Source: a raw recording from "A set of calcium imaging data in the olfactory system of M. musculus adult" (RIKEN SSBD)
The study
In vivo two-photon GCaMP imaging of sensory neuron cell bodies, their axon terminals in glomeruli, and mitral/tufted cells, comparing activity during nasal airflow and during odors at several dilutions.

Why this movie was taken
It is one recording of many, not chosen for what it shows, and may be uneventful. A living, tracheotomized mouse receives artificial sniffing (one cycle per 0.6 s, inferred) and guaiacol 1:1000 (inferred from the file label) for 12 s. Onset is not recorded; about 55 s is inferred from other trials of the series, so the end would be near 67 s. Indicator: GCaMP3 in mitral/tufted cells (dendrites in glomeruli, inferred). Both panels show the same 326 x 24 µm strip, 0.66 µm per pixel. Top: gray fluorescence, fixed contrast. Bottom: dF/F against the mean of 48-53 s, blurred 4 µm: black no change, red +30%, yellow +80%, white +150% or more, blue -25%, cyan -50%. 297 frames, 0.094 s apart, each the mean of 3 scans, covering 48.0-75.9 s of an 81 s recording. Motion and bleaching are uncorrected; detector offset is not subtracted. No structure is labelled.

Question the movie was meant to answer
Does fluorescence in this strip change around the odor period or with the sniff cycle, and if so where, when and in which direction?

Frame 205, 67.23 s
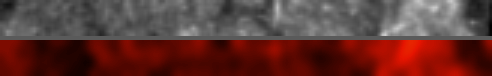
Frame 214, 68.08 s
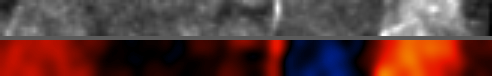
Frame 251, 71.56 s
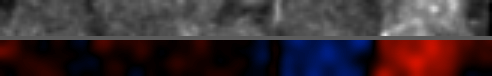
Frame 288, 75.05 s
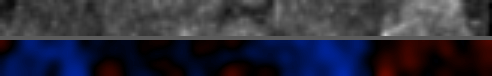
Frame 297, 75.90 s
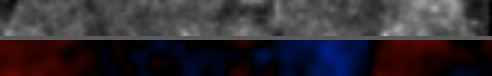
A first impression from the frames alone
A neighbouring glomerulus rebounds at odor end and decays over seconds while its partner goes below baseline. Seen: the end patch skips its usual trough near 67.2 s, rises to about 49% at 67.61 s (matching its largest odor-period peak) and fades to single-digit peaks by 75 s. Its rise begins while the neighbour is still above baseline and losing drive. Inference: release from inhibition coming from the strongly driven glomerulus, or an off response of its own sensory input. The neighbour's suppression does not ease as the rebound fades, so the two after-effects probably have different causes. The notes report the same pattern in three other guaiacol trials.

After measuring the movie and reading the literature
A glomerulus brightens when a smell stops
In four of four repeats of one smell in one field, a patch of mouse olfactory bulb brightens when the odor ends and fades over seconds, while the strongly driven patch beside it falls below its starting level; why is untested.

What cannot be settled comes first. The cause of this rebound is untested: there is no axon-terminal recording, no drug, no other odor duration or dose. The one test of G2 as the source that the movies allow found no anticorrelation.

In this strip of mouse olfactory bulb, glomerulus G2 is driven hard by guaiacol, in a burst at every artificial sniff. The patch beside it (End) responds more weakly. It already follows the sniff cycle before odor, and its odor response starts 0.35 to 0.85 s after G2's.

When the odor ends the two part, in four of four trials. G2 passes below baseline within a second and stays near -12% to the end of the movie. End's sniff-averaged signal rises from about 18% to 30-33% within two sniffs and fades to about 5% over seven seconds. The rise begins about 0.5 s after the last burst, while G2 is still above baseline. The step varies from 7 to 19%. It exceeds anything in the odor or later periods in all four trials, but in trial 2 pre-odor drift was as large. The rebound comes near the largest odor peak in two of four, and the trough is skipped in two of four. The main movie is the strongest case.

Movement, saturation, scattered light and averaging do not explain it: in-plane shift is at most 0.31 um, neighbours move in opposite directions across a sharp border, and the step reaches End's far side. Axial movement cannot be measured. Bleaching cannot explain G2's undershoot, since another patch returns to zero.

End declines during odor, and trials with a larger decline have a larger step (n = 4). Something that builds during odor and lifts at its end would do this. It could be inhibition in the bulb or suppression of End's own sensory input; I hold these equal. Glutamate imaging elsewhere favours input. G2's drive is nearly constant across trials while the rebound varies 2.6-fold, which argues against G2 alone.

The phenomenon is known. The nearest paper opened, PMC13066794, reports lasting OFF responses in mitral/tufted glomeruli, anticorrelated with ON responses, including rebound and post-odor suppression. What is left is sniff-resolved detail for one adjacent pair: the rebound is mainly tonic, while G2 keeps about a third of its pre-odor sniff rhythm. I withdraw a 90 ms delay in End's rhythm; the clock-free shift is 10-48 ms and provisional. The source paper was not found.

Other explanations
1. OFF response, recovery or washout of End's own sensory input: about 42%, equal to release from bulb inhibition. For: late onset and decline during odor; slow fade, with the far-left patch also fading from 13 to -4%; PMC8059884 finds suppressed M/T calcium nearly always matched by suppressed glutamate. Against: G2 and the middle-left patch stop within about a second, so washout needs strong differences in affinity. Axon-terminal imaging would decide; unavailable.
2. Intrinsic or centrifugal rebound in M/T cells: about 13%. Not tested; the strip at x 280 shows a second time course.
3. Focus or motion: about 2%. Shifts at most 0.31 um, neighbours change in opposite directions; axial movement cannot be measured.
4. Out-of-focus light from G2: about 1%; it would lower End at offset.
5. Processing: below 1%. Three-scan means every 0.094 s sample a 0.6 s sniff about six times; the step appears in both panels and in whole-sniff means. The baseline window sets the zero but cannot make a step at offset. The excerpt ends at 75.9 s, so full recovery is not seen.

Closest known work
Nearest: PMC13066794 (opened in passages): M/T dendritic calcium in mouse glomeruli; ON and OFF responses anticorrelated and long-lasting, with suppression after offset and rebound after suppression; release of inhibition suggested, mechanism undefined. Same: cell type, compartment, opposite after-effects. Different: awake, GCaMP6f, 5 s odors, population vectors; in the passages read, no artificial sniffing, adjacent pair or sniff-resolved timing. End here is also excited during odor, so not a pure OFF glomerulus. Left as new: sniff-resolved description of one adjacent pair under artificial sniffing.
PMC3578271 (opened in passages): OFF calcium responses in juxtaglomerular neurons, shown to follow offset by varying duration. Different: cell bodies, other dyes.
PMC8059884 (opened in passages): glutamate and calcium in M/T glomeruli; suppression mostly inherited from input. Bears on mechanism.
PMC6397952 (opened in passages): M/T spiking reports concentration decrements. Different: spikes, steps.
PMC11908152 (opened in passages): more odor increases suppression in some M/T glomeruli; fits both main accounts.

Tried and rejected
Absolute sniff-phase delay of about 90 ms: withdrawn, depends on the assumed clock. G2 as source: sniff-by-sniff anticorrelation looked for and not found. Suppression of End at odor onset: deviations of -6, -7, +2, -6%, near noise. Step null test: passed against odor and later periods in 4 of 4, failed against pre-odor drift in T2. Registration, saturation and duplicate frames do not account for the rebound. Spill-over: step extends to End's far side. Exponential fits failed in T1-T2. Gray-panel sizes were inflated about twofold, so colour decoding was used. The last literature search was refused because the quota was used, so novelty rests on a limited search.

